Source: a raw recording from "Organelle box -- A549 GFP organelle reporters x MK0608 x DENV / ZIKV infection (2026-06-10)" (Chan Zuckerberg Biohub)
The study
Live human lung adenocarcinoma cells (A549), each well carrying one GFP organelle marker and one mCherry virus reporter, are filmed with or without dengue or Zika virus, and with MK-0608 (an inhibitor of viral genome replication) or its solvent DMSO.

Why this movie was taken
It is one field of well C1, dengue virus plus DMSO, so no drug. Other movies with this marker show uninfected and MK-0608-treated wells. Top left: GFP-SEC61B, an endoplasmic reticulum marker. Top right: label-free phase, one plane. Bottom left: mCherry pAL40, a dengue infection sensor; from general knowledge, such sensors are designed to change location in the cell when cut by the viral protease. Bottom right: merge, GFP green, mCherry magenta. Spinning-disk confocal, 0.352 µm per pixel. Four frames, 0, 6, 12 and 18 h after the first; filming began a few hours after virus was added (exact delay and dose not given). Cells can move, divide or detach unseen between frames. GFP is a maximum projection that may miss part of the cell depth; the projection used for mCherry is not stated. Fluorescence has gamma 0.7, fixed contrast and possible saturation; bleaching, drift and focus are uncorrected. Fields of one well may overlap and are not independent replicates.

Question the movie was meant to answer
Do the distributions of the endoplasmic reticulum marker and the dengue sensor, or the cells' appearance, change over 18 h in this well, and if so when and in which cells?

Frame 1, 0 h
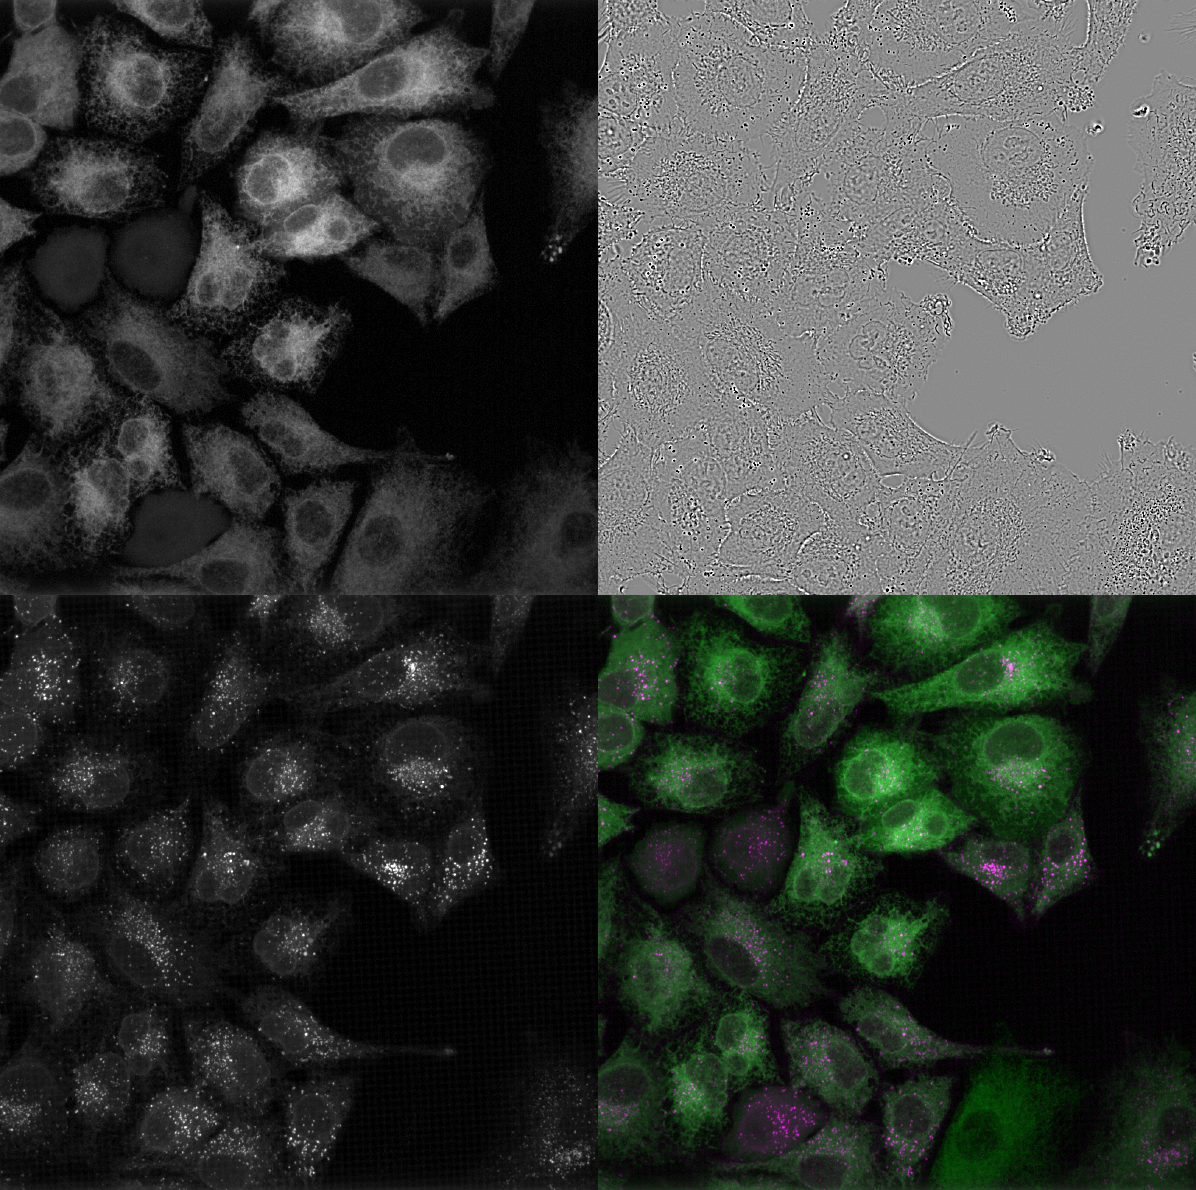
These A549 cells are the host in which dengue virus builds its replication machinery on endoplasmic reticulum (ER) membrane. GFP-SEC61B, a subunit of the ER's protein-translocation channel, reports where that membrane lies. In other work, dengue polyprotein is made and cleaved at the ER, and replication vesicles form by invagination of its membrane, often near the nucleus. The pAL40 sensor should move, probably into the nucleus, once viral NS2B-NS3 protease cuts it. Without drug, genome replication is free to proceed, so the test is whether ER and sensor reorganise, and in which cells.

At this first time point the ER looks largely ordinary: it rims the nuclei, is dense beside them, and in flatter cells thins into a lacy peripheral network. The sensor sits mainly in cytoplasmic puncta, often clustered beside the nucleus, over a faint diffuse and nuclear-rim signal. No nucleus is clearly filled, so cleavage is not evident yet. The puncta may be lysosomes, where mCherry resists degradation, or sensor aggregates; they do not by themselves indicate infection.

Expression is uneven: three cells have dim, featureless GFP but sensor puncta, and one large spread cell has GFP with almost no sensor. Several nuclei are lobed or multiple. The cells are spread and attached, bordering open substrate.

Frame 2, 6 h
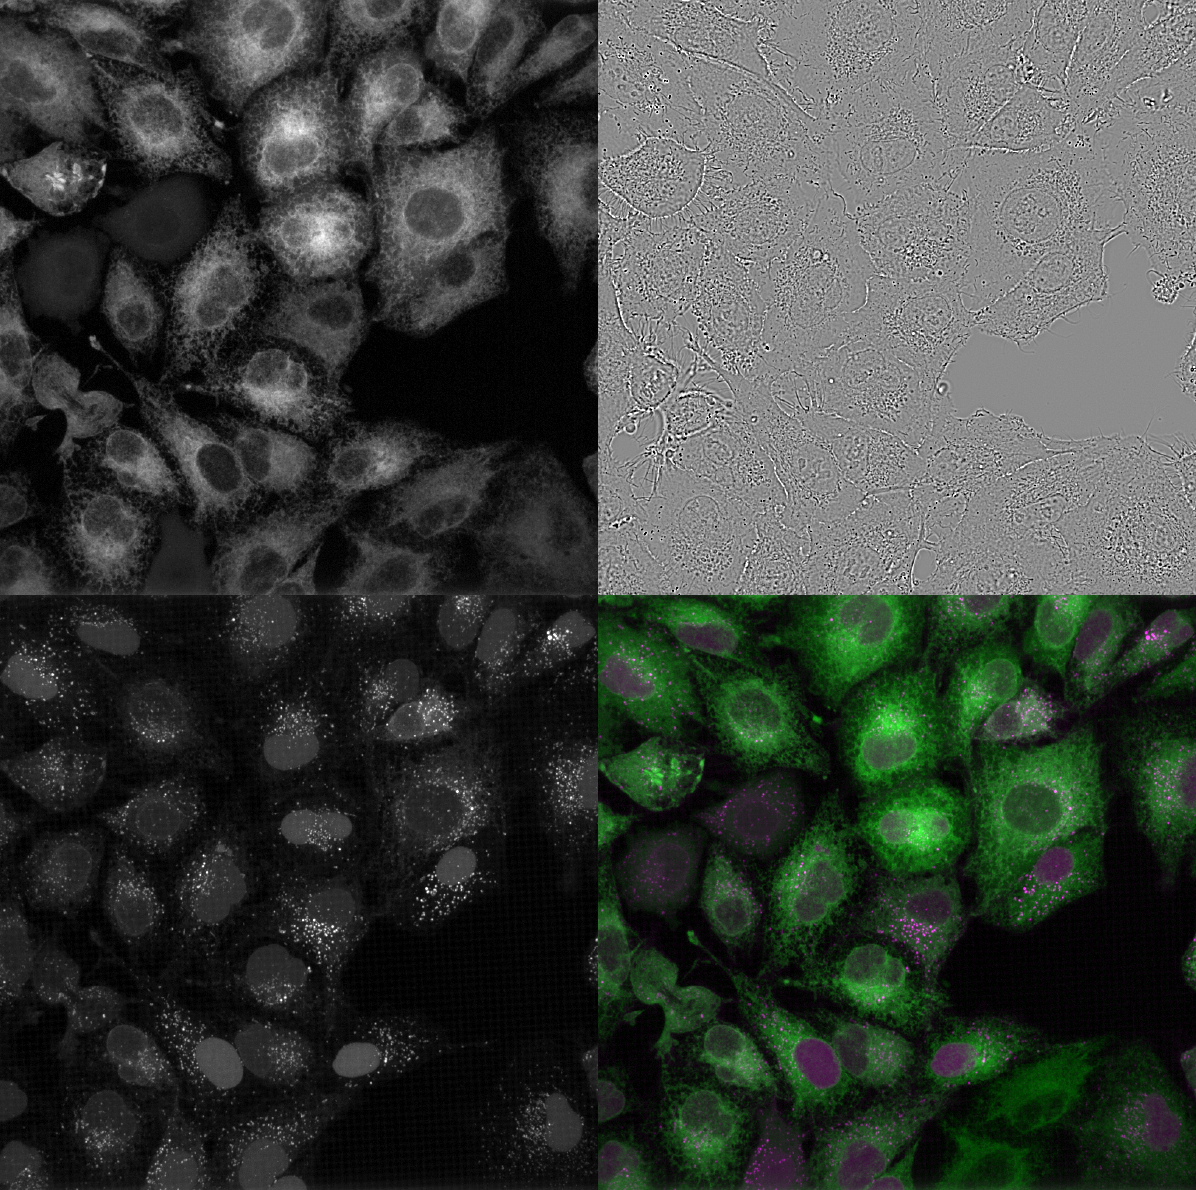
Viral protease has probably become active in many of these cells. The pAL40 sensor, mainly in cytoplasmic puncta at 0 h, now fills nuclei: about 19 of 33 exceed a level that only one of 24 sampled nuclei passed at 0 h, as expected if NS2B-NS3 cleavage frees a fragment that nuclear import then retains. A similar ER-anchored sensor starts moving about 8 h after dengue is added (PMC9640912). The response is uneven: a small cell bordering the open substrate and the binucleate, ER-bright cell have clearly switched, while the large cell beside the first keeps a nucleus no brighter than its cytoplasm. The two neighbouring GFP-dim cells also lack strong filling. This spread probably reflects different times of viral entry and translation, or different sensor expression. Nuclei sampled in an uninfected field at this time do not fill, which favours infection as the cause.

Sensor puncta persist even in switched cells, so that pool is not fully released.

The ER keeps its nuclear rim and peripheral network in most switched cells, so the sensor changes before any obvious ER rearrangement. Two cells are exceptions: one has contracted on retraction fibres with patchy, streaked ER. A smooth, two-lobed form, rounded on retraction fibres and streaked through its narrow waist, is probably a cell finishing division; neither lobe has a sensor-filled nucleus.

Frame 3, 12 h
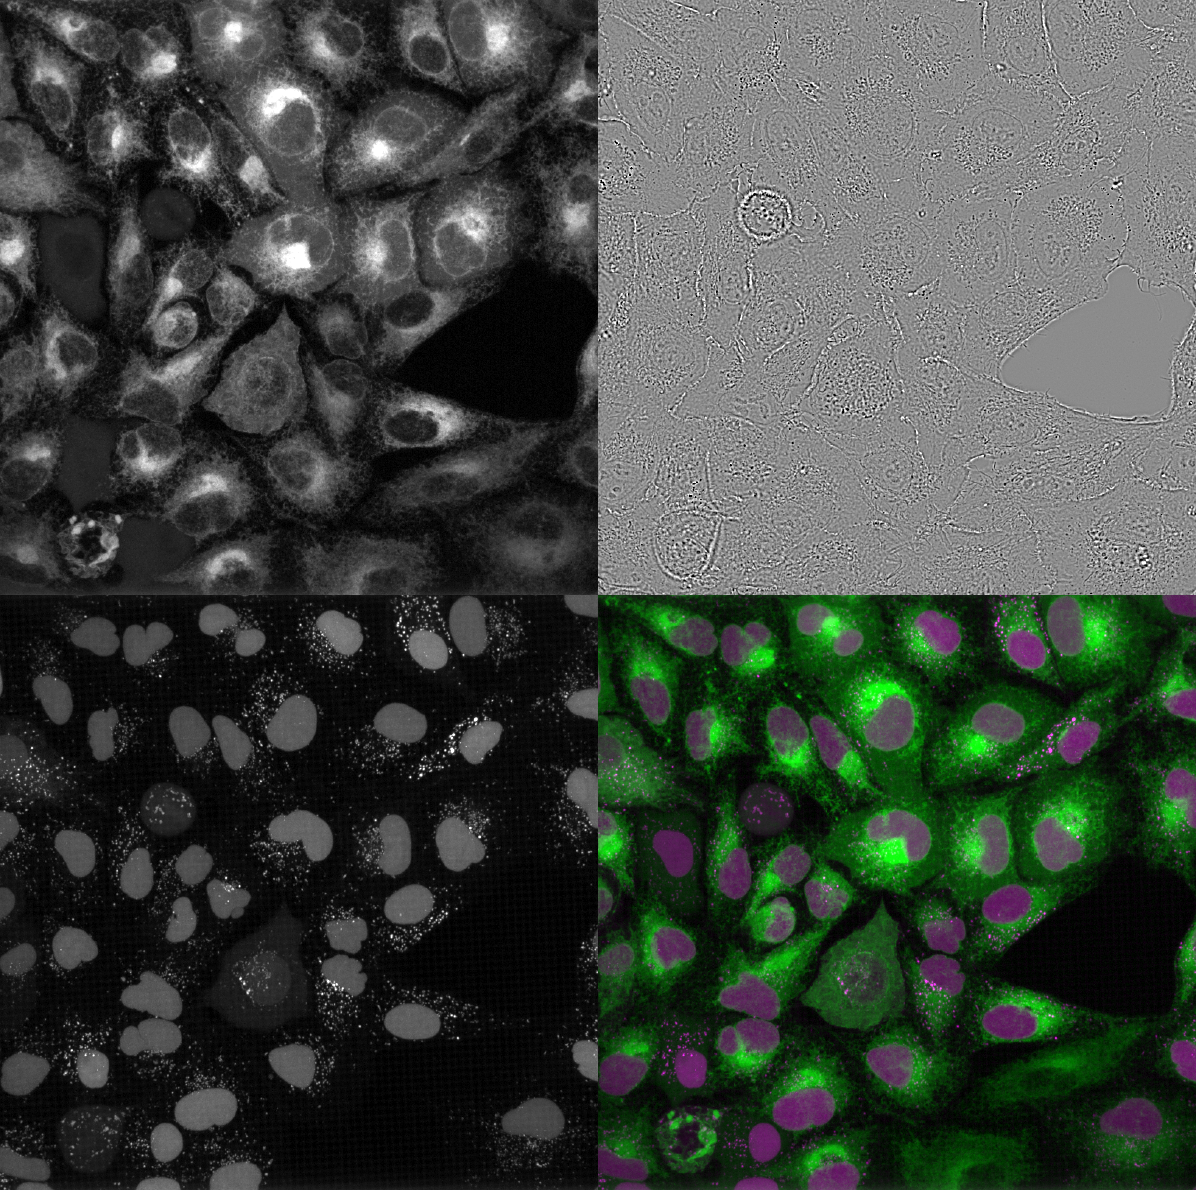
The ER has now reorganised in most cells, in step with near-universal sensor switching. GFP-SEC61B concentrates into a dense mass against one side of the nucleus, often filling its indentation, while a thinner network persists outward. In other work, flaviviruses including dengue gather ER into perinuclear replication compartments (PMC10754076), and that is probably what is happening here; single vesicles are too small to resolve. A local rise in membrane or SEC61B, or ER stress, could also contribute.

The sensor fills nearly every nucleus, including those of three flat GFP-dim cells. A large spread cell and one at the field's edge lack strong filling, and both keep an evenly spread ER, which suggests the two changes go together. Two sensor-poor cells have nevertheless gathered ER into a band beside the nucleus, so a dark nucleus need not mean no infection. The 6 h order still supports protease activity preceding ER remodelling, though the bright ER between the nuclei of the binucleate cell then may have been an early case.

One GFP-dim cell near the field's lower edge has probably divided, since two now lie there with small, bright nuclei; sensor switching has therefore not stopped the cell cycle everywhere.

Two cells have rounded up with diffuse sensor, one with patchy, hollowed ER; mitosis and injury both fit. Most remain attached, so remodelling has not yet brought widespread cell loss.

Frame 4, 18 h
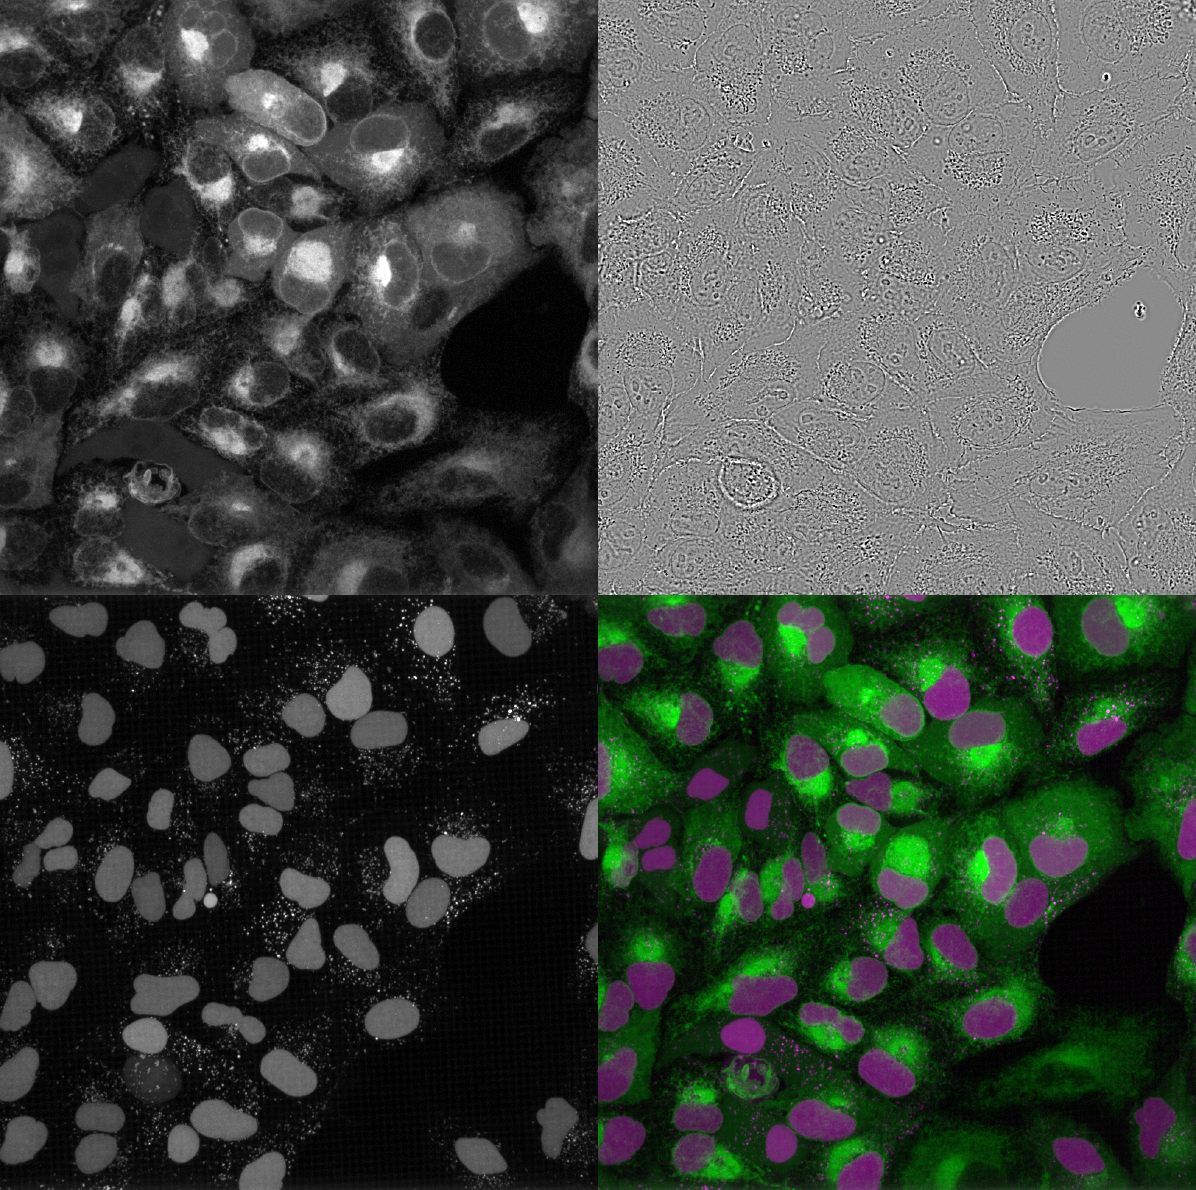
The infected-looking cells now consolidate the ER change. SEC61B is packed into a compact, often sharply bounded mass that caps or indents the nucleus, most strikingly one as large as the nucleus beside it, while the outer network stays thin. The gain since 12 h is small beside the earlier jump. Continued growth of viral replication membranes would explain this, though membrane crowding or ER stress remains possible. In phase, coarse granules gather over some of these masses, perhaps vesicles or lipid droplets, though focus may contribute.

Nearly all sensor-expressing cells have filled nuclei, and the evenly spread central cell can no longer be identified. Two sensor-poor cells still hold gathered ER beside dark nuclei. In drug-treated infected fields at this time many nuclei also fill, later and less completely, yet large ER masses are rare; protease activity alone therefore seems insufficient for them.

Where the GFP-dim cell had rounded, two flat GFP-dim cells now sit with filled nuclei, so it probably divided. A neighbouring GFP-dim cell has gone from one filled nucleus to two smaller ones, so a switched cell can probably still divide. The hollowed cell, probably the same one, is still round, favouring injury or mitotic arrest, and a sensor-bright sphere about 6 µm across in a crowded group may be a dying-cell fragment. The layer otherwise remains attached: by 18 h, remodelling greatly outpaces visible death.

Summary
Dengue virus makes and cleaves its polyprotein at the ER, and in other work it folds that membrane into replication compartments. Here the host ER and the protease sensor both change over 18 h without drug. At 0 h, SEC61B marks an ordinary ER, with a nuclear rim, dense perinuclear network and lacy periphery, and pAL40 is mainly in cytoplasmic puncta. By 6 h the sensor fills more than half the nuclei to varying degrees, probably because NS2B-NS3 has begun to cleave it, while most switched cells keep an ordinary ER. By 12 h nearly all nuclei are filled, and in most cells the ER has gathered into a mass beside the nucleus. By 18 h these masses are somewhat more compact and often indent the nucleus. This order suggests that viral translation and protease activity come before large-scale membrane remodelling. Most cells stay attached and a few round up. Division probably continues: the three GFP-dim cells of 0 h appear to give six nuclei by 18 h, and the field goes from about 35 cells to more than 50, though some may have moved in.

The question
Yes: both distributions change, and the movie answers when clearly but in which cells and why only partly. The sensor shifts between 0 and 6 h in a subset, then in nearly all sensor-expressing cells by 12 h. The ER shifts mainly between 6 and 12 h and consolidates by 18 h. Two cells with unfilled but sensor-expressing nuclei at 12 h keep an evenly spread ER, but two sensor-poor cells gather ER by 12 h and keep it, and GFP-dim cells switch their sensor without a readable ER. Appearance changes less: granules gather over some ER masses, and few cells round up. Six-hour gaps prevent reliable tracking of single cells. Other fields support infection as the cause: in two uninfected fields nuclei do not fill and the ER does not gather over 18 h, while a second field of this well repeats both changes. In two infected fields with MK-0608, many nuclei fill by 18 h but large ER masses are rare. The drug thus delays the sensor and largely separates it from the ER change, as expected if incoming genomes are translated but membrane remodelling needs the extra viral protein that replication supplies. In other work, dengue proteins expressed without replication can form replication vesicles (PMC8540793), so a shortage of viral protein may be the limit. These are single wells per condition.

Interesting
1. Some cells at 12 and 18 h have a smooth GFP haze outside the ER mass instead of a lacy network. The peripheral ER may have become too fine to resolve, or GFP may have been released from SEC61B. I am moderately sure of the pattern but unsure of the cause. A second ER marker at higher resolution and a GFP immunoblot would separate these.

2. The open substrate shrinks through 18 h, from about 5,600 to 1,300 µm², while most bordering cells have filled nuclei. Cells with active sensor therefore probably still spread or migrate. The shrinkage is clear, though drift and cell division may contribute. A gap in a drug-treated infected field also closes, so this is not peculiar to remodelled cells. Gap-closure rates in matched gaps would test whether infection slows it.

3. Sensor puncta persist in switched cells but become finer: their total signal falls by about 30% and their mean area by about 15% over 18 h. Bleaching alone is a poor explanation, because in two uninfected fields the puncta shrink less and their total signal rises slightly or falls by about 20%. Lysosomes may have dispersed, or an aggregate pool may be draining slowly through cleavage or turnover. My confidence is moderate for the pattern and low for the cause. A lysosome dye and a cleavage-resistant sensor would help.

